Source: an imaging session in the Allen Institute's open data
# A motor cortex neuron that earns a drink, then fires again for nothing

For 23 minutes, one neuron in a mouse's motor cortex controlled a water spout. When the cell was active the spout moved closer, and the mouse won 94 of 123 trials this way. Yet the neuron's activity fitted the task poorly. It weakened just as the spout came within reach. Three seconds after the reward, when nothing could be gained, it was as active as in the burst that had won the water. Twice it fell silent for half a minute while two neighbours burst together.

The simplest reading is that the interface borrowed a cell that already had a place in the cycle of waiting, licking and drinking, although no trace from before the task is available to confirm it. This is one session in one mouse, with 19 hand-picked cells, so the findings describe these cells and do not estimate proportions in the cortex.

## The circuit and the task

The cells lay 125 micrometres deep in primary motor cortex, near the top of layer 2/3. Neurons in this layer combine sensory and long-range input with local excitation and pass the result to the deeper layers that drive movement. The mouse, a five-month-old female, was head-fixed under a two-photon microscope. She carried the red calcium indicator jRGECO1a in cortical neurons, and the cells are most likely excitatory. She was also prepared for labelling noradrenaline neurons, but nothing here can be identified as a noradrenaline signal.

Each trial began with the spout pulled away and a sound. Whenever the fluorescence of one chosen cell, the conditioned neuron, passed a threshold, the spout could step 0.68 mm closer. Nine steps within ten seconds allowed a lick to release water. After a reward, the next trial waited until the neuron had quietened. The neuron's activity peaked about 0.3 seconds before each step, and no other cell did this. Imaging noise alone would have won almost no trials.

In published work on this task, mice improve within tens of trials, and the conditioned neuron gains more activity than most of its neighbours (Daie and colleagues, 2026, preprint). How much practice this mouse had is not recorded.

Activity is given below in standard deviations (SD) of each cell's own signal, above its resting level. Calcium is a slow, indirect report of firing. Licks registered only when the tongue touched the spout. The face was filmed, but the films were not available, so nothing here tracks pupil, mouth or limbs.

## 1. The conditioned neuron has a second peak, after the reward

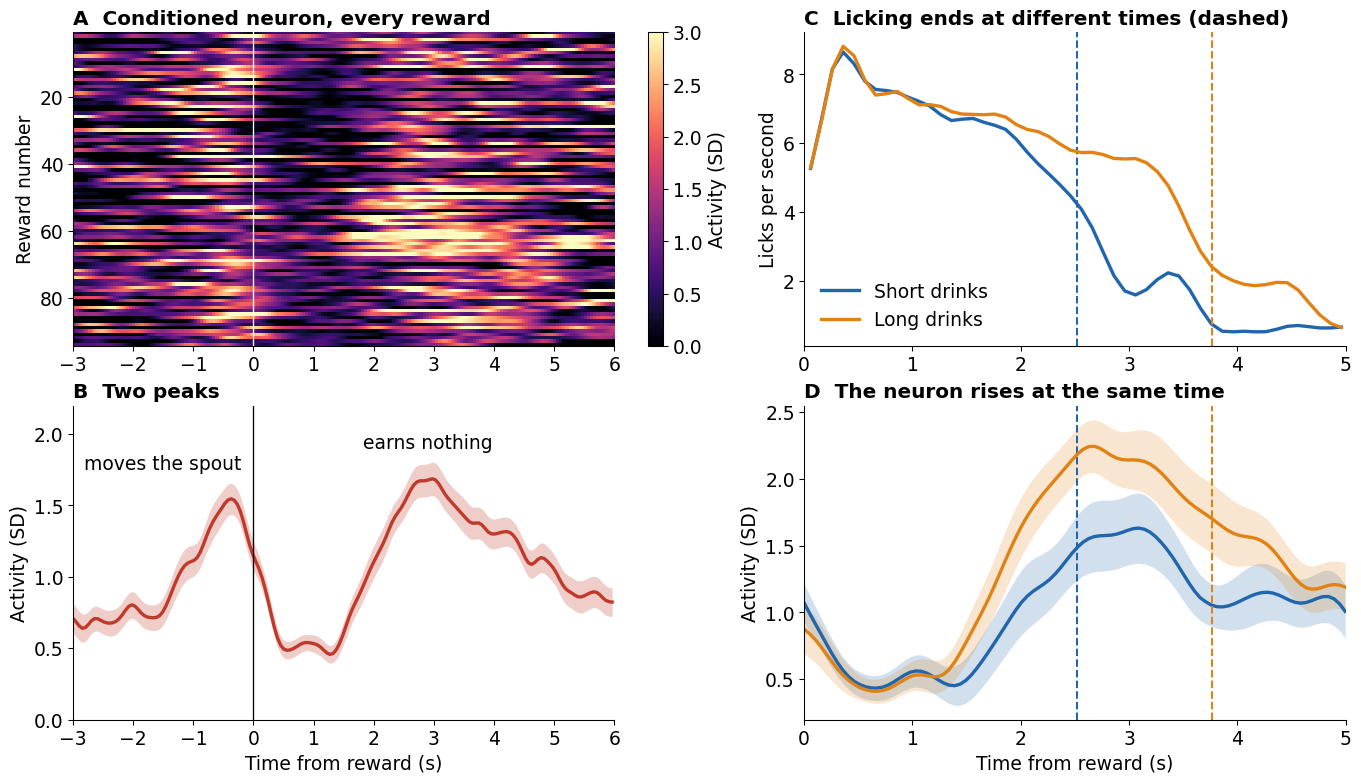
The neuron's first peak (A and B) is guaranteed, because a reward can only follow activity. It averaged 1.4 SD over the last second before water. As the mouse began to drink, activity fell to 0.5 SD. Then it climbed again, passing halfway at 2.0 seconds and peaking at 2.8 seconds. Between 2.5 and 4.5 seconds it averaged 1.5 SD, against 0.8 SD during the trials themselves. The rise followed 83 of the 94 rewards. It was already there over the first five, when it peaked earlier, at 2.2 seconds, after a shallower trough.

About 65% of the neuron's above-threshold signal fell outside the periods when it could move the spout, in 42% of the time. This had a cost. The cell postponed the next trial after 55 rewards, and the extra waiting took up a tenth of the session.

The second peak is no response to the spout leaving, which never happened sooner than four seconds after reward. The brain did shift slightly during drinking, but the cell's sensitivity to the measured shifts accounts for at most about a quarter of the rise.

Nor does the peak simply mark the last lick. Among drinks that ended with the spout still in place, short ones stopped at 2.5 seconds and long ones at 3.8 seconds, yet the neuron reached half height at 2.0 and 1.9 seconds (C and D). The long drinks show a taller peak because only an active neuron kept the spout in place that long. Across all rewards there was a modest link, with the rise about 0.4 seconds later when late licking was most vigorous. In either case the cell recovered while the tongue was still working at about six licks per second.

Daie and colleagues also saw raised activity after reward and described it as lingering from the end of the trial. In this cell a clear trough separates the two peaks, so the second is new activity. My guess is that intense early drinking suppresses the cell, and that it is released as the drop runs out or the mouth changes its pattern of movement. A fixed drop would produce a nearly fixed delay.

## 2. The neuron strengthened early, then levelled off

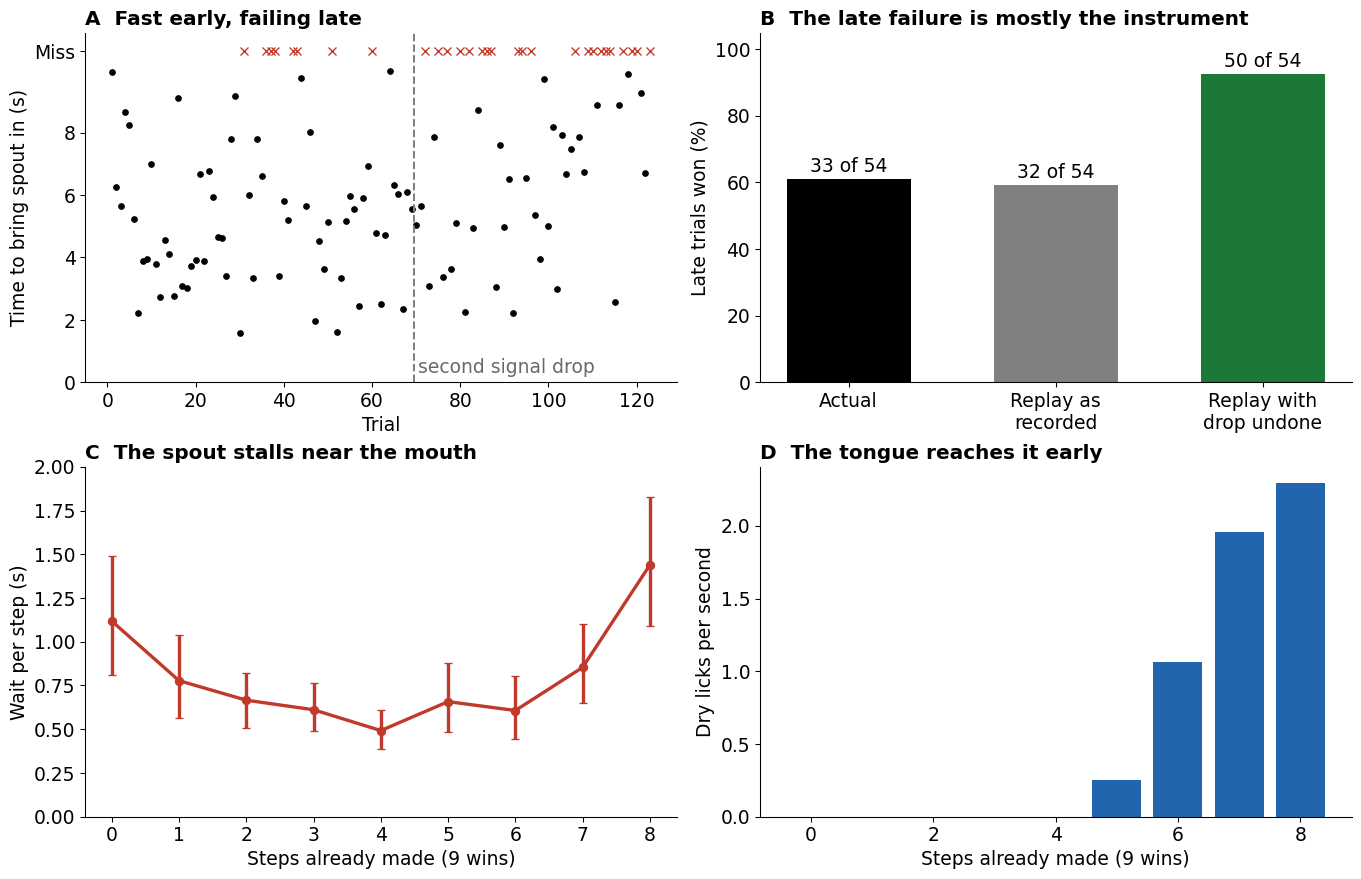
Over the first five trials the spout took a median of 8.2 seconds to arrive. Over trials 6 to 20 it took 3.9 seconds (A), and the neuron's activity within trials doubled, from 0.5 to 1.1 SD. That resembles the rapid learning reported for this task. But it rests on five starting trials, and from trial 21 on activity settled between the two levels, at 0.8 SD. Across the three thirds of the session it was flat, at 0.83, 0.86 and 0.78 SD.

The start cue brought no lasting rise in the neuron's activity (a change of −0.03 SD), although two active neighbours rose by about 0.4 SD. There was only a flicker of 0.3 SD as the spout withdrew, shared by several cells and possibly mechanical. This indifference may reflect how the cell was picked, since Daie and colleagues deliberately condition busy cells with weak cue responses.

Timing gave the mouse no advantage either. Replaying the recorded activity through the spout's rule reproduced 92% of trial outcomes and gave 90 wins. Starting the same trials at random nearby moments gave 95 wins, with a 95% range of 87 to 104. A cell this busy would have won as often without regard to the cue.

Late in the session the mouse seemed to tire. She won 61 of the first 69 trials but only 33 of the last 54. Most of that decline belongs to the instrument. Twice, the signal of all 19 cells dropped abruptly by a similar amount, in bright and dim cells alike, as expected from a shift in the detector's zero. The threshold was lowered after the first drop but not after the second, which left it about 30% further from the neuron's resting level. With that drop undone, the same activity wins 50 of the 54 late trials (B), although a replay cannot say how the mouse would have reacted.

The neuron therefore faced a harder task for ten minutes and did not raise its average output to meet it. Perhaps winning six trials in ten was too little pressure. The early gain may have been a change of engagement or posture, which would need no change in synapses.

## 3. The neuron weakens as the spout comes within reach

A cell driven by the prospect of reward should push hardest near the goal. This one pushed hardest halfway there (C in the figure above). After a slow first step, the spout waited 0.64 seconds per step in mid-travel. For the last two steps it waited 1.13 seconds, and for the very last, 1.44 seconds. The neuron's activity fell from 0.8 SD in mid-travel to 0.5 SD near the mouth, and small shifts of the brain could explain up to about a third of that fall. Of the 29 misses, 18 ended only one or two steps short.

The stall appeared in each third of the session. After allowing for time in the trial and time since the previous step, the odds of a further step were 38% lower near the mouth (95% interval 27 to 47%). Replays from random starting times showed no such stall, so it is not just the natural end of a burst.

The stall comes where the tongue is already hitting the spout, at about two dry licks per second (D). The first dry lick of a trial nearly always came within half a second of a step (103 of 106), as it would if the step carried the spout onto a tongue that was already reaching. Of 164 later licks that ended a pause, only 24% followed a step that closely, against 9% expected by chance. The neuron stood at 1.8 SD before first licks but only 0.3 SD before these later ones. Its apparent lead over licking therefore probably runs through the apparatus: the cell moves the spout and the spout meets the tongue.

The stall suggests a negative feedback loop. The neuron brings the spout close, the mouse switches to trying to drink, and that state turns the neuron down, as real drinking may. The switch is inferred, and single licks do not seem to be the brake. Near the mouth, steps were about as frequent just after a lick as without one (0.53 and 0.58 per second), though lick-free time was scarce.

## 4. Neighbours peak at different stages of the drink

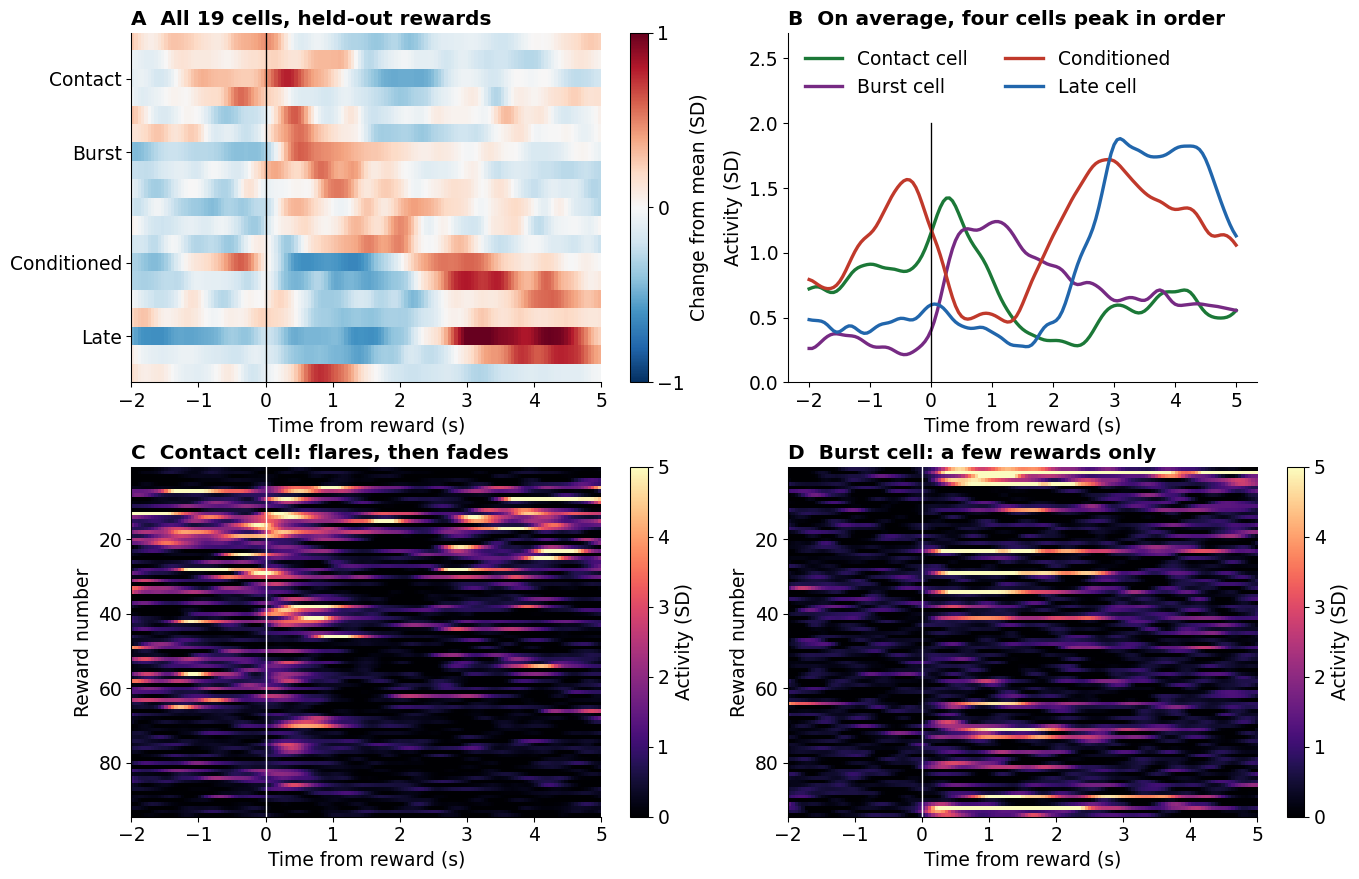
A drink lasted about three seconds, and different cells peaked at different points in it (A and B). The order found on half of the rewards held on the other half, with a rank correlation of 0.78. One neuron, here called the contact cell, peaked at 0.3 seconds. Another, the burst cell, peaked near one second. The conditioned neuron followed. Three late cells came after it as licking wound down, reaching half height at 2.7, 2.7 and 3.2 seconds. The strongest of these rose after 82 of 94 rewards, making it as dependable as the conditioned neuron.

The early part of this order belongs to the averages and was seldom played out in a single drink. The contact cell exceeded 2 SD on 18 rewards and the burst cell on 15, but both did so on only two.

All 19 signals varied around reward more than chance allows, but that count flatters the circuit. Two cells that produced almost no calcium transients also passed, presumably through surrounding tissue and small brain movements. In raw brightness, five cells had modulations at least three times larger than either of those two: the four drawn in B and one further late cell. They carry the evidence for an order.

The cells were otherwise largely independent, with a median correlation of 0.03 between pairs. Even the late cells, whose average time course resembles the second peak, did not share its fluctuations. When the conditioned neuron's second peak was large, theirs tended to be slightly smaller (correlations of −0.16 to −0.31).

A single wave of arousal or background fluorescence would move these cells together, so it explains the order poorly. More probably each cell receives a different mix of touch and movement signals from successive stages of drinking. Nothing here shows that one cell drives the next.

## 5. The contact cell flares during the fast trials, then fades

The contact cell was more active with the spout near than far (0.8 against 0.45 SD). It also rose just after dry licks, so it did not need water. Yet it sank to 0.3 SD in mid-drink, while the tongue struck the spout six times a second. It may therefore report reaching for the spout or first meeting it, but not touch as such.

Its history was striking (C). It gave no response to the first five rewards, although the mouse licked freely. It switched on at the sixth, just as trials became fast. Its rate of clear calcium transients went from 1.8 per minute in the first five trials (two events) to 18.4 in trials 6 to 20. The rate then fell to 8.5 in trials 21 to 60, to 5.7 in trials 61 to 100, and to 2.0 at the end.

The amount of licking cannot explain the tenfold rise, since it increased only from 157 to 183 contacts per minute. The later decline is less secure. Licking halved, several other cells also lost transients, and slow fading of the indicator may contribute. Apart from the two drops shared by all cells, its resting brightness ended only about 4% below where it began, so it had not simply left the image.

Pyramidal neurons in motor cortex are known to respond to a novel reward and to habituate over days of conditioning (Lee and colleagues, 2022). This cell rose and fell within minutes. It may have been recruited by a vigorous movement that the mouse tried, found useful and gradually dropped. With one onset in one cell, the coincidence with faster trials is only suggestive.

## 6. The burst cell answers one reward in six

The burst cell's smooth average hides a response that was usually absent (D). On 15 of 94 rewards it rose by more than 2 SD, averaging 4.3 SD. On the others its median response was 0.06 SD. The large responses reached half height 0.3 seconds after the water and stayed above it for more than two seconds. The mouse licked equally on both kinds of trial, 14.2 times in the first two seconds.

The cell answered all of the first five rewards, exactly those the contact cell ignored. It also favoured rewards that had been slow to come. It burst on 11 of 36 trials that took more than six seconds, but on only 4 of 58 faster ones.

That looks like a signal of surprise, but three observations argue for caution. The preference for slow trials was marginal once the first five were set aside (7 of 32 against 3 of 57; p = 0.03 to 0.07, depending on the test). Rewards that followed a miss were no more effective than others, with 3 bursts in 18. And the cell gave equally large bursts with no water at all, as the next finding shows. An occasional movement, such as a shift of the forelimbs while drinking, would fit as well.

## 7. In three of the conditioned neuron's long silences, another pair takes over

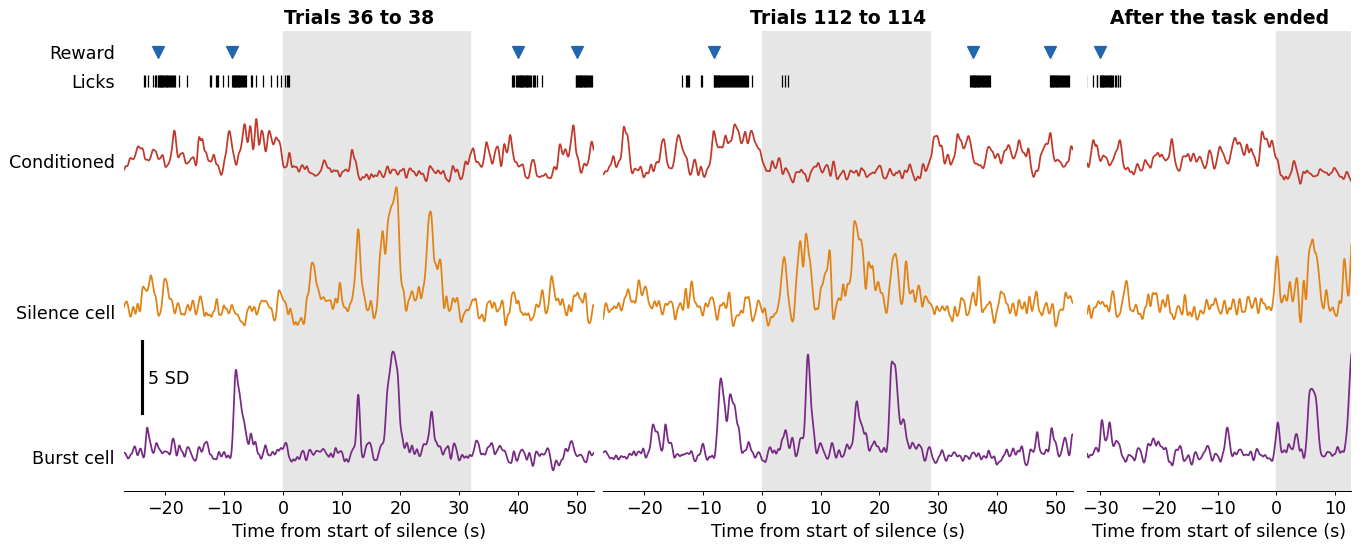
The conditioned neuron's quiet spells typically lasted under three seconds. Five lasted more than twelve. The two longest, of 32 and 29 seconds, each spanned three consecutive misses.

These were not periods of general cortical quiet. One neighbour, the silence cell, had little to do with reward and was mostly inactive during the task. The five long spells made up 7% of the recording but held 69% of the time it spent strongly active, above 3 SD. None of 2,000 time-shifted comparisons produced so large a change in any neighbour. The burst cell joined in, often at the same moments. Seven of its 26 large events came during these spells, at least 16 seconds after any water, and 18 of the rest followed rewards.

The pattern appeared in the two longest silences and again after the task had stopped, when no cue or reward was being given. It was weak or absent in the other two spells, so low activity in the conditioned neuron is not enough to produce it. The two partners are separate cells, since each could fire without the other. The brain's average position did not change in the silences, which argues against the conditioned neuron slipping out of focus. Its side-to-side jitter, however, nearly doubled along one axis.

The extra jitter hints that the mouse was doing something else, perhaps grooming or adjusting her posture. Mice are known to move between engaged and disengaged states that can be predicted from pupil size and uninstructed movements (Hulsey and colleagues, 2024). Here, three episodes suggest that such a change can swap which motor cortex cells are active. Local inhibition between the groups could do this, and so could a change in their inputs.

## What the cells suggest together

The conditioned neuron was weak near the spout and in early drinking, returned in late drinking, and shut off during episodes that engaged other cells. Its activity followed what the mouse was doing more closely than the cue that announced when it would pay, though it may have been picked for ignoring that cue. These ties to behaviour probably set both the stall before the reward and the delay after it. Whether one body movement lies behind the neuron's useful and useless peaks is the main open question, and tracking the face and forelimbs would be the direct test.

